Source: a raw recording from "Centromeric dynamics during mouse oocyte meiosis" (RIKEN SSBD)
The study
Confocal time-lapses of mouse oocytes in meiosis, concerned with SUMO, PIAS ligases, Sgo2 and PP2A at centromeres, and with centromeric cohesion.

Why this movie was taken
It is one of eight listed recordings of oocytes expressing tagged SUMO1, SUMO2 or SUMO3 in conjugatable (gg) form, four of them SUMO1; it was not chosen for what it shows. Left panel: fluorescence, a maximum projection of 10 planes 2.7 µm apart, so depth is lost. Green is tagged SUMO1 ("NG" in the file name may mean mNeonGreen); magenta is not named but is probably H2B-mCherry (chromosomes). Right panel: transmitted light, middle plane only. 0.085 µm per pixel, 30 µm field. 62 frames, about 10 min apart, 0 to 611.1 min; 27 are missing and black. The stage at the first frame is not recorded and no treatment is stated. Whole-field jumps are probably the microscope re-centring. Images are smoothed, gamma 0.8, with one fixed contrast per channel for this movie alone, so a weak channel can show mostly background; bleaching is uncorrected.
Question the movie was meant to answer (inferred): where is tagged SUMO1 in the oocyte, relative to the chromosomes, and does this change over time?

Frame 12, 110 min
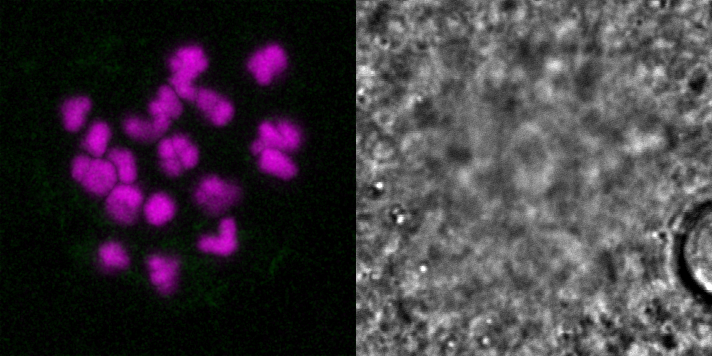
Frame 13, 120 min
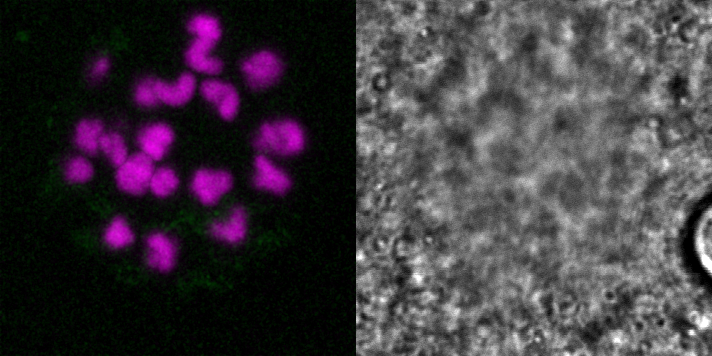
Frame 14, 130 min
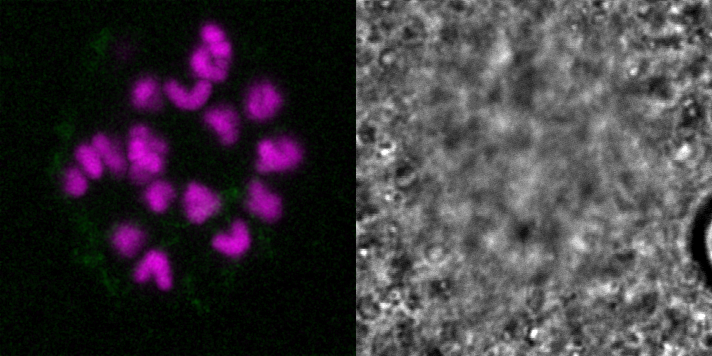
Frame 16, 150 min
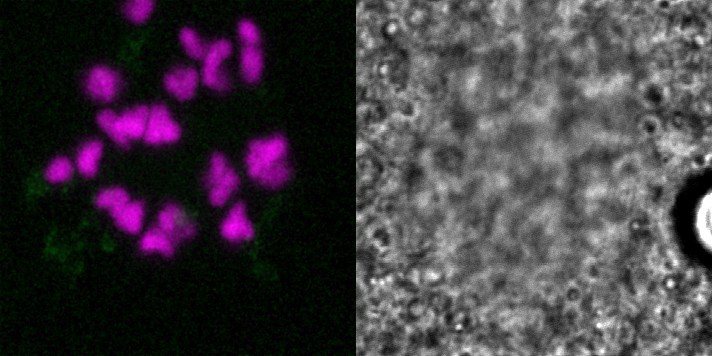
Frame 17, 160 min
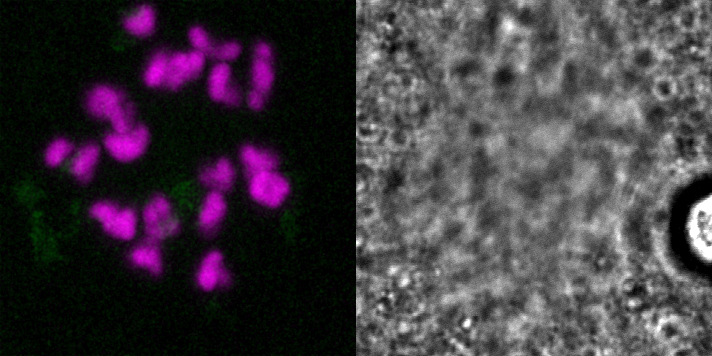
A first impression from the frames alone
A SUMO1 shell outlives envelope breakdown, gathers into strands, fragments and rounds into compact bodies. Frames: after breakdown a faint SUMO1 outline encloses the chromosomes. It thickens into strands (110-130 min), breaks into clumps (150-190 min) and becomes separate compact bodies (200-230 min), while most chromosomes stay SUMO1-negative. Knowledge: RanGAP1 modified by SUMO1 sits at nuclear pores and can stay with pore-bearing membranes. Inference: this may be envelope or pore-rich membrane that keeps SUMO1 for hours and is remodelled around the forming spindle. Annulate-lamellae-like membrane, SUMO1 condensates or tag aggregates are alternatives.

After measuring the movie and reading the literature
SUMO1 at an egg nucleus's old border
After the nucleus of a mouse egg cell breaks down, material carrying the small protein tag SUMO1 appears around the chromosomes as an outline or strands and, over roughly two hours, gathers into small bodies that are later mostly lost from view; this was seen in four of four SUMO1 recordings and in neither of the one SUMO2 and one SUMO3 recordings opened.

The tests that would settle identity and mechanism could not be run: these movies carry no nucleoporin, RanGAP1, lamin, membrane or microtubule marker, no nocodazole and no non-conjugatable SUMO1. What follows separates what is seen from what is inferred.

When a mouse oocyte resumes meiosis its nuclear envelope breaks down and the chromosomes stay in a granule-poor territory where the spindle forms. In this movie tagged SUMO1 leaves the chromosomes, and then a faint signal around them forms meshwork and strands at 110-130 min, clumps at 150-190 min and bodies at 230-250 min, with one body left at 321 min. Solidity rises from 0.70-0.78 to 0.94 at frame 25, slipping to 0.86 at frame 26; the inverted image yields almost nothing.

The strand-to-body sequence is visible in 4 of 4 SUMO1 oocytes. Measured compaction supports it in 3 of 4; in L3 the numbers are erratic. In the single SUMO2 and single SUMO3 movies opened, with the same tag, the detector finds the bright remnant at 60 min but from frame 12 (SUMO2) or 10 (SUMO3) at most two specks per frame. That argues against a general tag aggregate. It is only one oocyte each, with missing frames and a noisier SUMO2 movie.

The inferred explanation is envelope-derived material carrying SUMO1, perhaps RanGAP1 on pore remnants. A rim appears around the nucleus in early frames of 4 of 4, and L4 shows a closed outline at 30-70 min that breaks and gathers. But that link is clear in only 1 of 4. In L2 the outline nearly vanishes at 60-90 min, detected signal rises in all four, and only 15 of 51 body-frames look hollow. New assembly along the old border therefore remains possible. Spindle-pole material is less likely, because MTOC ribbons come earlier and merge into two poles. Gathering by the spindle is inferred from timing alone, and I no longer claim clearance before division, since green bodies are present again at L4 frame 51.

Raw-data limits: ten planes 2.7 µm apart in maximum projection cannot have created the sequence in four oocytes, but folds of a sheet may look like strands, a body may brighten as it meets a plane, and inside versus outside the chromosome mass is undetermined. Smoothing blurs small rings; missing frames hide transitions.

Nearest opened paper: PMC4671610 puts SUMO1 on pores and annulate lamellae in somatic cells. Persisting lamina is known in pig and human oocytes. Left as new, in what I could read, is the live SUMO1 sequence in mouse oocytes. The source paper was not found and its Figure 1E may show it. I rate this a repeated new case of a known kind.

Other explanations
The 75% above splits into pore-type material (about 50%) and rival 1.

1. Lamina or another envelope protein with SUMO1, without pores (about 25%). For: lamina persists after breakdown and compacts in pig and human oocytes. Against: SUMO1 on lamins is not shown here.

2. New SUMO1 condensates or annulate lamellae at the territory edge, not an old shell (about 15%). For: summed signal rises in 4 of 4; L2 outline dims first; L3 has no earlier outline; most bodies not hollow. Against: L4's closed outline at 30-70 min.

3. MTOC or spindle-pole material (about 5%). For: ribbons then fragments on the envelope. Against: those precede or surround breakdown and merge into two poles; here scattered bodies hours later.

4. Tag or overexpression artefact (about 5%). Against: not formed by the same tag on SUMO2 or SUMO3, one oocyte each, at overlapping diffuse levels (linear medians 1.4-2.8 SUMO3, 4.5-8 SUMO2; 2.8-3.9 L2, 5-6 L3). Not excluded: a SUMO1-specific overexpression effect.

5. Noise or display scaling (under 1%): inverted control nearly empty.

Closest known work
Nearest: PMC4671610 (opened). Same: endogenous and YFP-tagged SUMO1 colocalise with RanGAP1 on nuclear pores and annulate lamellae. Differs: somatic cells, not oocytes after breakdown; both pore types said to disassemble at mitotic onset. Left as new here: the live strand-to-body sequence of SUMO1 signal in mouse oocytes, and its absence in the SUMO2 and SUMO3 movies opened.

PMC10014578 (opened): nuclear lamina persists after breakdown and compacts in pig and human oocytes. Differs: lamin, not SUMO1; mouse said to differ in chromosome clustering.

PMC11503394 (opened; review): in mouse oocytes lamin A/C surrounds the spindle and Nup160 is at its poles. Differs: fixed images, no SUMO1, and the poles do not match these scattered bodies.

PMC4501430 (opened): MTOC ribbons and fragments on the mouse oocyte envelope; different timing and fate.

PMC13180977 (opened): annulate lamellae foci fuse and their clustering needs RanBP2, in somatic cells.

PMC4616058 (abstract opening only): SENP3 on mouse oocyte spindles. PMC532004 (could not be opened): differing dynamics of SUMO paralogues, title only.

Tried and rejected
Clearance before division: dropped as a claim. Large bodies are gone from the field by frame 31 in L4 and 27 in L5 (a stray object at L5 frames 28 and 30), down to one at frame 33 in L2; L3 still has two objects at frame 34, the last frame printed. Two round green bodies sit beside a crescent at L4 frame 51 and a dot is present in L5 frame 46: they could be survivors. Exit from the 30 x 30 x 27 µm volume is also possible.
New recruitment: the rise in summed signal is not proof, since threshold, maximum projection and field changes bias it.
Mean radial profile around the chromosome hull: gave a step, not a rim peak, in SUMO1 movies, and a step in SUMO3 too; it does not support the shell, which rests on images.
Saturation: none in L2 after frame 1; L2 frame 1 (the rim frame) is saturated, and some L4 and L5 bodies are, so those peaks are lower bounds.
SUMO2 sensitivity: L16 has higher noise (SD about 2.6, against 1.6-1.9 in L2 and L3), so strands as faint as L2 frame 12 could be missed there; peaks like L3's (19-40) would mostly pass. L22 is quieter (SD 1.1-1.4). Both lack many frames (L22 has none between 10 and 17).
Late crescent between oocyte and polar body in L4 and L5: a separate structure.

